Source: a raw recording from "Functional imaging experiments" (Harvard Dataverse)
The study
27 tethered Drosophila, each with one mushroom body output neuron type labelled (MBON03, MBON04 or MBON22), were imaged by two-photon microscopy in five 5-minute trials: alone, second fly out of sight in a waiting room, second fly just let in, and 1 h and 2 h later.

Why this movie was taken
It is trial 4 of 5 for one adult female, inferred from its label to be single-housed, head-fixed on an air-supported ball; a second fly entered 1 h earlier and is still there. The alone trial is the control. Neurites of MBON22 (MBON-calyx) express both indicators. One field, three panels: top, GCaMP6s (green, calcium); middle, GCaMP6s dF/F, black (0 or less) through purple and orange to pale yellow (2 or more), F0 being each pixel's 20th percentile in this movie, dim pixels damped; bottom, tdTomato (magenta, calcium-insensitive). Single plane, 0.386 µm/pixel, orientation unknown; 300 frames 1.00 s apart, each the mean of 8 raw frames, rigidly aligned and smoothed. No timed stimulus; walking and encounters are not shown. Focal drift, deformation and bleaching are uncorrected, so changes shared with tdTomato may not be calcium. The authors excluded the first minute because scan onset appeared to affect fluorescence.

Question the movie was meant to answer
Does calcium in MBON22 neurites change over five minutes with another fly present, and if so when and where?

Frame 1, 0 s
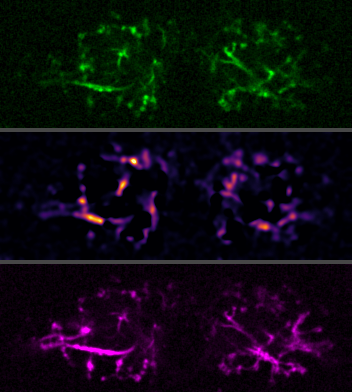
The two arbors are probably the left and right MBON22 neurons, each spreading branches through a mushroom body calyx, where projection neurons carry odour information to Kenyon cells. In other work, Kenyon cells also have output synapses in the calyx and release acetylcholine there, so MBON22 can probably read their activity close to where it begins. Excitation would open calcium-permeable channels; GCaMP6s reports the resulting calcium over roughly a second, too slowly to resolve single spikes. The trial asks whether calcium changes after an hour with another fly, whose scent, movement or sound could recruit this circuit directly or through arousal and walking.

Both arbors combine thicker neurites with fine twigs bearing bead-like swellings, probably synaptic varicosities. GCaMP6s is already above its movie baseline in patches on both sides, most strongly along part of one arbor's thick neurite, in an inner branch and at a varicosity on the rim, while neighbouring segments remain near baseline. Some outer branches are strong in tdTomato but weak in GCaMP6s, so structure alone does not set the calcium signal. I would not call this a social response yet: scan onset, focus or later bleaching could raise these initial values.

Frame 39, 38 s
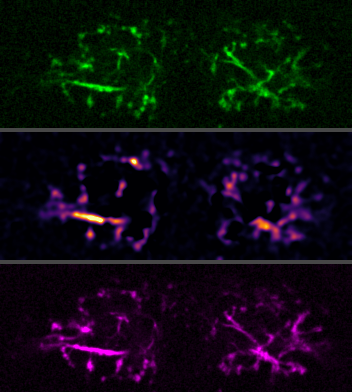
MBON22's outer branches, those farthest from the midline, probably raise their calcium together in both arbors between about 18 and 30 s. At 24 to 29 s their GCaMP6s relative to tdTomato is about 40% above its level at 4 to 14 s, and it is easing by 36 s, while tdTomato holds the same branches at steady strength. The inner branches and varicosities do not share this rise, so one part of each neuron may be driven, perhaps by arousal or movement. Scan onset is a serious rival this early: relative GCaMP6s is lowest in the first seconds.

The strongest dF/F is mostly not neural activity, because the brain keeps swinging in depth. The long thick neurite returns at about 10, 19, 22, 30 and 38 s and shortens in between, in tdTomato as well as GCaMP6s, which calcium cannot cause. At 15 to 16 s the swing is far larger and long fibres sweep across the first arbor. Walking or other body movements could push the brain, but behaviour is not shown. The strong patches I noted at 0 s therefore largely mark segments that are out of focus when their baseline is set.

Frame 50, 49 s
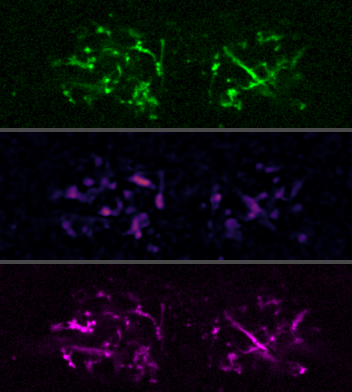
MBON22's inner branches show no clear calcium change here, while its outer branches continue a slow shared decline. In both arbors the outer GCaMP6s falls by about a tenth relative to tdTomato between 38 to 44 s and the end of this stretch, in line with the rise near 25 s fading over some twenty seconds. That is slow for GCaMP6s clearing a single burst, so input to this part of the neuron may be dwindling gradually, although scan onset could still contribute.

The brain again moves the neurites through the imaging plane. Both arbors lose the view with the long thick neurite by 40 s, regain it at 45 s and lose it again by 47 s, with tdTomato changing shape alongside GCaMP6s. So fast and bilateral a displacement suggests a body or head movement, perhaps walking, grooming or feeding-muscle contraction, but none is visible. At 44 s the thick neurite is only partly back, so the brain moves along a continuous range of depths. By 49 s, GCaMP6s is modestly higher than at 40 s in an inner branch and several varicosity-rich patches, but tdTomato also rises there, so a further depth shift may explain it.

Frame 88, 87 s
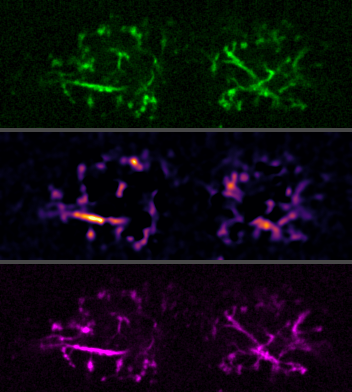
The brain swings in depth about every seven seconds from 49 to 87 s, and between the swings MBON22 calcium stays nearly level. The long thick neurite and, at the larger swings, its looped outer end come into the plane at about 53, 59, 66, 71, 78 and 87 s, usually for only a second or two, in tdTomato as well as GCaMP6s. The bursts of strong dF/F that go with them are therefore mostly changes of plane. Such regular timing suggests a recurring motor or visceral rhythm, perhaps a feeding-muscle or abdominal movement, rather than separate encounters with the other fly; none of these is visible.

The views between swings can be compared fairly, because tdTomato then shows the same branches and varicosities. In them GCaMP6s in the inner branch only wavers, partly with tdTomato, and the outer branches, after their slow decline, stay near one low level on both sides. There is no clear step as the first minute ends. A level signal does not mean silence: steady firing would be absorbed into each pixel's baseline, so the neurons could be tonically active with the other fly present.

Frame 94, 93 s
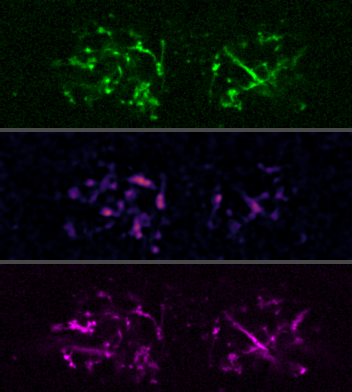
The brain most likely settles back to its earlier depth within a second, and MBON22 then shows no clear calcium response through 93 s. By 88 s the thick neurite has faded in tdTomato as well as GCaMP6s, while the curved inner branch and fine varicosities return on both sides. A true calcium decay would have left tdTomato unchanged, so the collapse of the strong dF/F does not show MBON22 falling silent.

GCaMP6s in the inner branch and several varicosities strengthens between 89 and 91 s, dips at 92 s and recovers by 93 s. During the dip, faint signal returns along the thick neurite of one arbor and more of the long neurite of the other. That opposite behaviour favours small movements in depth, perhaps from breathing-related or body muscles, over a pulse of synaptic input, though weak local calcium changes cannot be excluded. Some outer varicosities remain strong in tdTomato but weak in GCaMP6s, possibly because resting calcium or indicator content differs between branches.

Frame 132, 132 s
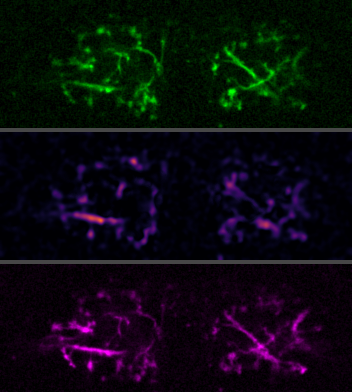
MBON22 calcium shows no sustained rise or fall from 93 to 132 s, in either the inner or the outer branches, while the brain keeps up its rhythmic swings in depth. The thick neurite returns at about 99, 105, 116 and 123 s, more weakly at 111 s, and is coming back again at 132 s, each time in tdTomato as well as GCaMP6s. The spacing stays near five to ten seconds, so whatever moves the brain continues through this stretch; a repeated muscle or gut contraction is a reasonable guess, but none is visible.

Between swings both arbors return to the same branches. GCaMP6s in the inner branch is weaker at 100 s, stronger at 119 s and weaker again at 126 s, but tdTomato there wavers by a similar amount, so this is mostly small differences in depth rather than calcium. With the second fly present, MBON22 could be quiet or firing steadily; a level signal cannot separate these. At 132 s the thick neurite and a forked twig sharpen in one arbor and other segments emerge in its partner. The inner branch's dF/F fades as it thins in both indicators, so neither the new strong patch nor this loss is good evidence of changed firing.

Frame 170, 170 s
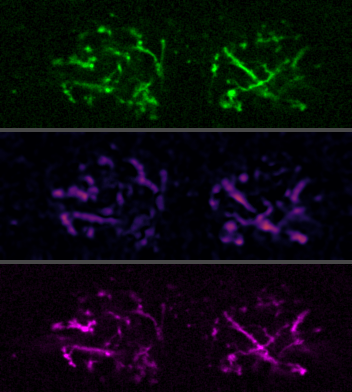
The brain makes its two most violent movements so far, at 156 and 162 s, and by 170 s the outer branches of both MBON22 arbors probably carry more calcium. In each lurch the arbors almost leave the plane within a second, long parallel fibres sweep across one side toward the midline, and the inner varicosities lose most of their signal in both indicators; the usual view is nearly back in between. Smaller swings come at 140, 146 and 152 s, and from 165 to 169 s the brain stays displaced with the thick neurite in view. A struggle or strong postural movement would fit, but behaviour is not shown.

At 170 s GCaMP6s in the outer branches is roughly 40 to 50% higher relative to tdTomato than at 134 to 151 s, on both sides. The partner's long neurite and rounded cluster do not outpace tdTomato, and neither do the inner branch and varicosities, so the rise is confined to one part of each arbor, like the rise near 25 s. It could be drive linked to movement or arousal. Depth remains a rival, since this intermediate plane is not the one held before 152 s, and nothing ties the change to the other fly.

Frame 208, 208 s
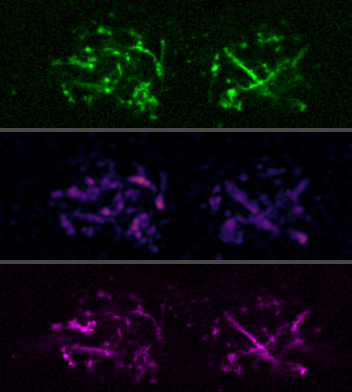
The outer branches of both MBON22 arbors probably lose calcium and then regain it, while the inner branches show no matching change. GCaMP6s there stays high relative to tdTomato until about 174 s, is roughly 30% lower at 188 to 193 s, rises again at 196 to 199 s and is highest at 203 to 208 s, with the two sides keeping step. Depth is a poor explanation for the fall, because tdTomato at 190 to 192 s shows nearly the same plane as at 170 s yet the outer GCaMP6s is much weaker. The rise at 164 to 170 s therefore looks more like real calcium. Input common to both neurons could do this over tens of seconds, but without behaviour its source is unknown.

The brain also sweeps through much of its depth range. From 175 to 187 s, apart from a brief relapse near 180 s, one arbor loses its thick neurite and shows its inner branch and varicosities, while the other's rounded cluster fades; tdTomato follows. By 189 s the thick neurite is back in both indicators, and smaller swings come at 193 and 201 s. The bursts of strong dF/F in these central structures are mostly displacement, probably from body movement.

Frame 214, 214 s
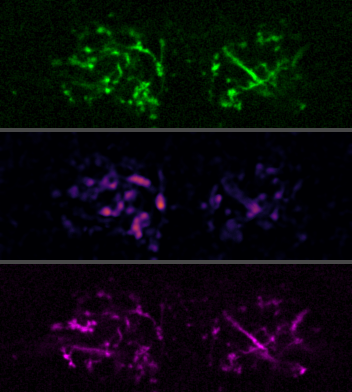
The brain most likely shifts in depth and holds there for about four seconds, so the strong dF/F burst in one arbor's inner branch and varicosities is mainly not an MBON22 calcium response. It builds through 209 s, stays nearly flat from 210 to 213 s, then drops within a second at 214 s. Over the same seconds that arbor's thick neurite fades in tdTomato, while the partner's rounded cluster weakens in both indicators; at 214 s these structures partly return. The view at the plateau resembles that at 176 to 183 s, so the brain seems to revisit a preferred position, perhaps set by posture or sustained muscle tension.

The outer branches on both sides probably lose some of the calcium they had gained by 208 s. During the hold tdTomato there falls to about half on one side, so depth explains much of the dimming, but when it partly returns at 214 s their GCaMP6s comes back less, about a fifth or more below its level relative to tdTomato at 208 s. A small calcium rise in the inner branch could still be hidden beneath the movement, and nothing here links either change to the other fly.

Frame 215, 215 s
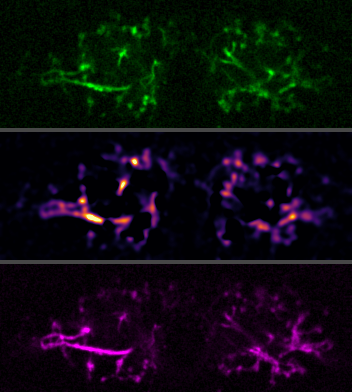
The brain most likely lurches through most of its depth range within a second, so the burst of strong dF/F across both arbors is mainly not MBON22 firing. One arbor's thick neurite lengthens and gains a looped outer end, while its curved inner branch and varicosity-rich patch give way to other twigs. Its partner's long straight neurite breaks up as a branching outer tree emerges. tdTomato shows the same replacements, and neurites cannot regrow in a second.

The partial return of the thick neurite at 214 s now looks like the first step of this larger swing away from the plateau position. A sudden release of posture or a body-muscle contraction could drive it, though behaviour is not shown. The partner's outer tree is strong in tdTomato but only modest in GCaMP6s, which argues against a large calcium surge there. A smaller bilateral rise accompanying the movement cannot be excluded.

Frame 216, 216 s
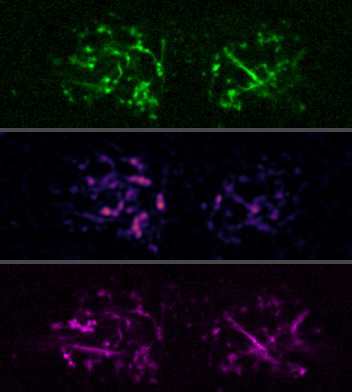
The brain most likely springs back within a second, ending the brief excursion at 215 s, and MBON22 shows no sign of a large calcium surge left behind. One arbor's thick neurite shortens, dims and loses its looped outer end, while its curved inner branch and varicosity clusters return. Its partner's long straight neurite reappears as the outer tree shrinks to fragments. tdTomato shows the same exchange, so the collapse of strong dF/F is mainly displacement. A swing lasting about a second fits a brief body or head movement followed by recoil, though behaviour is not shown.

This return weakens the bilateral rise I left open at 215 s: GCaMP6s usually fades over a second or so, so a strong burst should have left some glow. Instead, dF/F is low across the partner and moderate in the first arbor's inner branch and varicosities. A small or local calcium rise remains possible, since different segments are now in focus.

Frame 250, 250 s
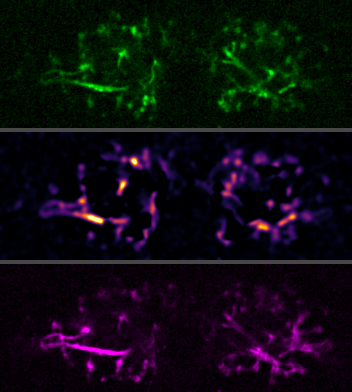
The outer branches of both MBON22 arbors probably brighten with calcium for several seconds and then fade, while the inner branches show no matching change. Their GCaMP6s relative to tdTomato is about 30% higher at 222 to 227 s than at 216 to 221 s, and falls below both by 240 to 249 s, in step on the two sides. The fall is not just depth: tdTomato shows nearly the same view at 227 s and at 244 to 248 s, yet the outer GCaMP6s is weaker in the later one. This resembles the slow rises near 25, 170 and 205 s, so input common to the two neurons is plausible, though its cause is unknown.

The brain meanwhile keeps swinging, with the thick neurite returning in tdTomato at about 220, 231, 238 and 242 s and, most strongly, at 250 s. From 222 to 229 s it instead fades, as dF/F strengthens in one arbor's inner branch and varicosities, and this view is back by 244 s. The opposite behaviour of these structures points to depth. At 250 s the looped end reappears, the curved inner branch is reduced to a short fork and the partner's outer tree emerges, in both indicators, much as at 215 and 45 s. The brain is therefore repeating a familiar extreme position rather than finding a new one.

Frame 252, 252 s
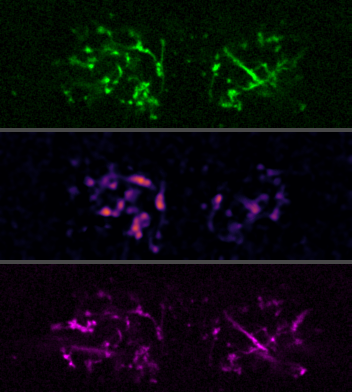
The brain most likely travels back through its depth range over two seconds and passes the usual plane, so MBON22's two phases of apparent calcium are mainly displacement. At 251 s one arbor's thick neurite has lost its looped end and its short fork lengthens into the curved inner branch, while the partner's long straight neurite returns. By 252 s the thick neurite is faint even in tdTomato, and the inner branch and varicosity cluster stand out, as in the 209 to 213 s plateau. The recoil is slower than at 216 s, perhaps because the muscles relax gradually.

dF/F is weak at 251 s but stronger at 250 and 252 s, probably because segments usually in focus set a high baseline, whereas those seen only toward the extremes have a low one. GCaMP6s in the varicosity cluster at 252 s slightly outpaces tdTomato, so a small local calcium rise is possible; the partner shows only weak dF/F.

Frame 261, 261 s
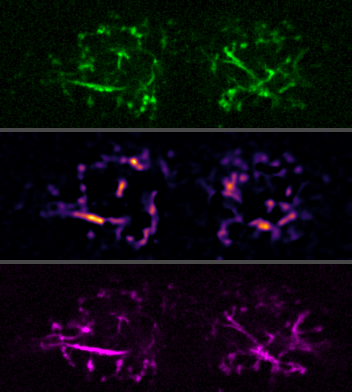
The brain probably holds one position for about seven seconds, then swings toward the opposite extreme between 259 and 261 s, so neither strong dF/F pattern is good evidence of an MBON22 response. During the hold, tdTomato shows nearly the same branches in both arbors. GCaMP6s in one arbor's inner branch and varicosities strengthens slightly to 255 s, then eases by 259 s. Weak local calcium could do this, but the partner's rounded cluster loses dF/F at 253 s, which suggests the brain is still settling in depth at first. The outer branches stay at a low level on both sides throughout, with no sign of the slow rise seen at 222 to 227 s.

By 261 s the thick neurite and its looped end are back, the inner branch is reduced to a short fork and the partner's outer tree emerges, in both indicators, as at 250 s but somewhat less far. This is one more in a long series of such swings since the trial began, which strengthens the case for a repeated body movement, though behaviour is not shown. The 252 s view now looks like arrival at a held position, rather than the gradual muscle relaxation I suggested.

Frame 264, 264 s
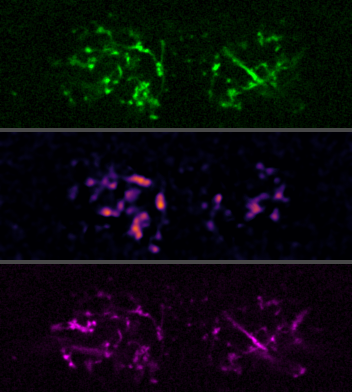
The brain most likely springs back from its latest extreme position within a second, then creeps slightly further in depth, so MBON22 again shows no clear calcium response. By 262 s one arbor's thick neurite is only a faint blur even in tdTomato, its curved inner branch and varicosity clusters have replaced the short fork, and the partner's long straight neurite is back, much as in the 252 to 259 s hold.

From 262 to 264 s GCaMP6s dF/F climbs gradually in the first arbor's inner branches and varicosities, while the partner's rounded cluster fades. tdTomato keeps nearly the same branches, so a weak local calcium rise is possible. However, the same opposite changes followed the return at 252 s, and tdTomato also dims slightly in the partner's cluster and outer tip. A fast recoil followed by slow settling of the brain, perhaps as tissue or muscle relaxes, fits better than synaptic drive to one arbor.

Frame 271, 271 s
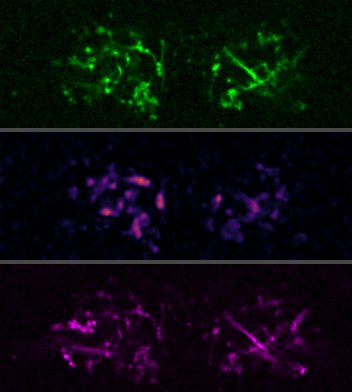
MBON22 shows no clear calcium response from 264 to 271 s; the brain stays near one depth and probably rocks slightly about it. GCaMP6s dF/F in one arbor's inner branch and varicosities eases by 266 s, peaks at 269 s and falls by 271 s. The partner's rounded cluster does the reverse: dF/F appears faintly there at 266 s, is lost by 269 s and becomes clearest at 271 s.

tdTomato keeps the same branches but, by 271 s, sharpens along the first arbor's thick neurite and brightens in the partner's cluster and outer tip. This favours a partial move back from the 264 s depth over synaptic drive to either neuron, although a weak local calcium rise in the cluster cannot be excluded. The repeated reversals also weaken my suggestion of one-way settling after recoil. Small posture changes or rhythmic muscle activity would fit better, but behaviour is not shown.

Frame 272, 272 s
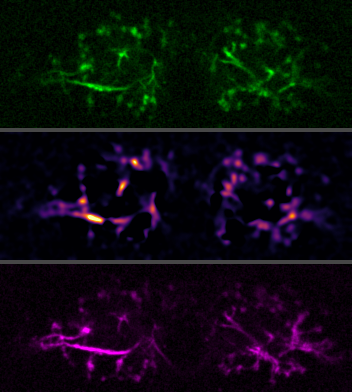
The brain most likely swings to its extreme position once more, within a second, so the strong dF/F across both MBON22 arbors is again mainly displacement. One arbor's thick neurite becomes long and sharp with its looped outer end, a short star-shaped fork replaces the curved inner branch, and the varicosity cluster thins. Its partner's long straight neurite gives way to a forked twig and the outer tree. tdTomato shows the same exchange, and dF/F falls to baseline where neurites left the plane, which a widespread calcium rise would not do.

The sharper thick neurite at 271 s now looks like the start of this swing, as at 214 s, rather than only rocking about one depth. The last swings, at 250, 261 and 272 s, are about eleven seconds apart, slower than the roughly seven-second spacing for much of the trial up to 163 s. A recurring motor act that slows, such as grooming or proboscis movement, would fit, but behaviour is not shown. The outer tree's GCaMP6s is again modest, though a smaller movement-linked calcium rise could be hidden.

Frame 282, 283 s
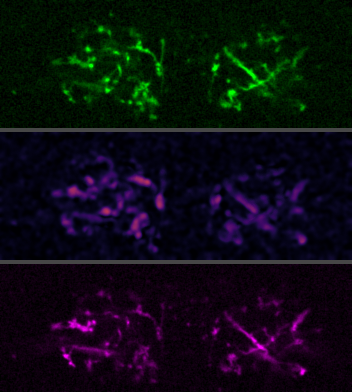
The outer branches of both MBON22 arbors probably gain calcium here, as the brain lingers near its extreme position and then returns. By 277 s GCaMP6s rises well beyond tdTomato in the first arbor's thick neurite (about 45% against 15% since 272 s) and in the partner's outer tree (about 60% against 20%). By 279 s the brain is back, and the outer branches on both sides show about 50% more GCaMP6s relative to tdTomato than at 262 to 271 s, holding to 283 s. The inner branches and varicosities do not share this. It is one of the strongest bilateral changes of the trial, and it fits the slow outer-branch rises near 25, 170 and 205 s. Drive to this part of the neuron during a long movement is a reasonable guess. The plane after 279 s differs a little from that before 272 s, so depth may add to its size.

The strong dF/F while displaced is still largely a change of plane. At 274 s the partner's long straight neurite partly returns in tdTomato, by 277 s its outer tree dominates again, and by 279 s the curved inner branch and long straight neurite are back in both indicators. This longer stay shows that the extreme can be held, so a changed posture is as plausible as a repeated brief motor act.

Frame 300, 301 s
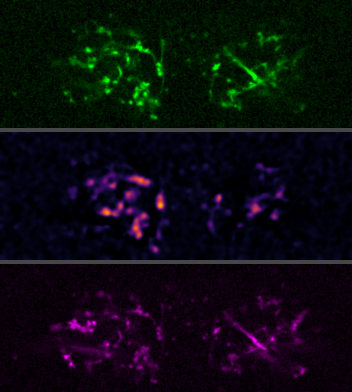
MBON22's outer branches slowly lose calcium in both arbors as the trial ends, while its inner branches stay nearly level. Relative to tdTomato, outer GCaMP6s falls by about a fifth from the start of this stretch to 298 to 301 s, on the two sides together. That is too slow for GCaMP6s simply clearing one burst, so activity in this part of the neuron probably declines gradually after the rise at 277 to 283 s.

From 283 to 292 s the brain probably creeps in depth again: in tdTomato, one arbor's thick neurite blurs and its partner's rounded cluster and outer tip dim. Meanwhile, dF/F strengthens in the first arbor's inner branches and varicosities and shrinks along the partner's long neurite toward its branch point, which fits displacement. A small swing back near 297 s is undone by 301 s. In the similar views at 264 and 301 s the inner branches match closely in both indicators, yet the outer branches are still somewhat higher at 301 s. Across the five minutes the inner arbor gives no convincing response, but the outer branches rise and fall together several times. Steady firing with the other fly present cannot be excluded, and tying these changes to that fly needs comparison with the alone trial at matched depth.

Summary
Each hemisphere has one MBON22, whose dendrites cover the calyx, the posterior pedunculus and the ventral lateral horn (PMC4273437), so it can probably sample odour-related activity there. GCaMP6s reports its calcium over about a second, while tdTomato shows which branches are in focus. The two arbors, probably left and right neurons, changed view together because the brain swung in depth throughout the trial: about every seven seconds from 28 to 164 s, less regularly afterwards, violently at 15–16, 156 and 162 s, and with a long stay at an extreme from 272 to 277 s. Most strong dF/F marks these swings. Between them the inner branches and varicosities stayed nearly level. The outer branches behaved differently: relative to tdTomato, their GCaMP6s rose and fell together on both sides, peaking near 25, 170, 205, 225 and 280 s, each rise lasting several to tens of seconds. From about 50 to 150 s they stayed low.

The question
Calcium probably does change, but mainly in the outer branches. GCaMP6s relative to tdTomato there is about 40–70% higher at 24–29 s than at 54–64 s, and about 35–45% higher at 169–174 s than at 188–193 s, when tdTomato shows closely similar planes within each comparison. The two sides track each other closely, and tdTomato's pattern explains only about a tenth of the variation. The first rise falls in the minute the authors excluded, and the last, after 277 s, has a less exact depth match. The inner arbor gives no convincing response: at 264 and 301 s it is almost identical. The second fly cannot be credited. In the earlier trial with that fly out of sight, the same outer branches also fluctuate together, and the alone trial shows a different plane. Tonic firing would be absorbed into F0, and behaviour is not shown.

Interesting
First, the outer branches of both arbors change together while the inner branches do not. This could be a separate compartment of MBON22, perhaps with its own input, or neurites of another labelled cell. I am fairly sure of the shared change, but unsure of its source. Tracing the branches in a volume, then imaging both parts with walking recorded, would test it.

Second, the swings in depth are strikingly regular. A motor or visceral rhythm is likely, but which one is unknown. Swings about seven seconds apart also occur late in the trial with the second fly out of sight, so they need not be social. Synchronised leg, abdomen and proboscis video with fast volumetric imaging would identify the cause. Several outer-branch rises follow large movements, but this timing is loose.

Third, the outer branches have roughly three to five times less GCaMP6s relative to tdTomato than the inner ones, steadily enough for me to be fairly confident. Lower resting calcium or uneven indicator content could explain it. Saturating GCaMP6s with calcium and ionophore would separate these, and local acetylcholine application could then test whether the branches respond independently.

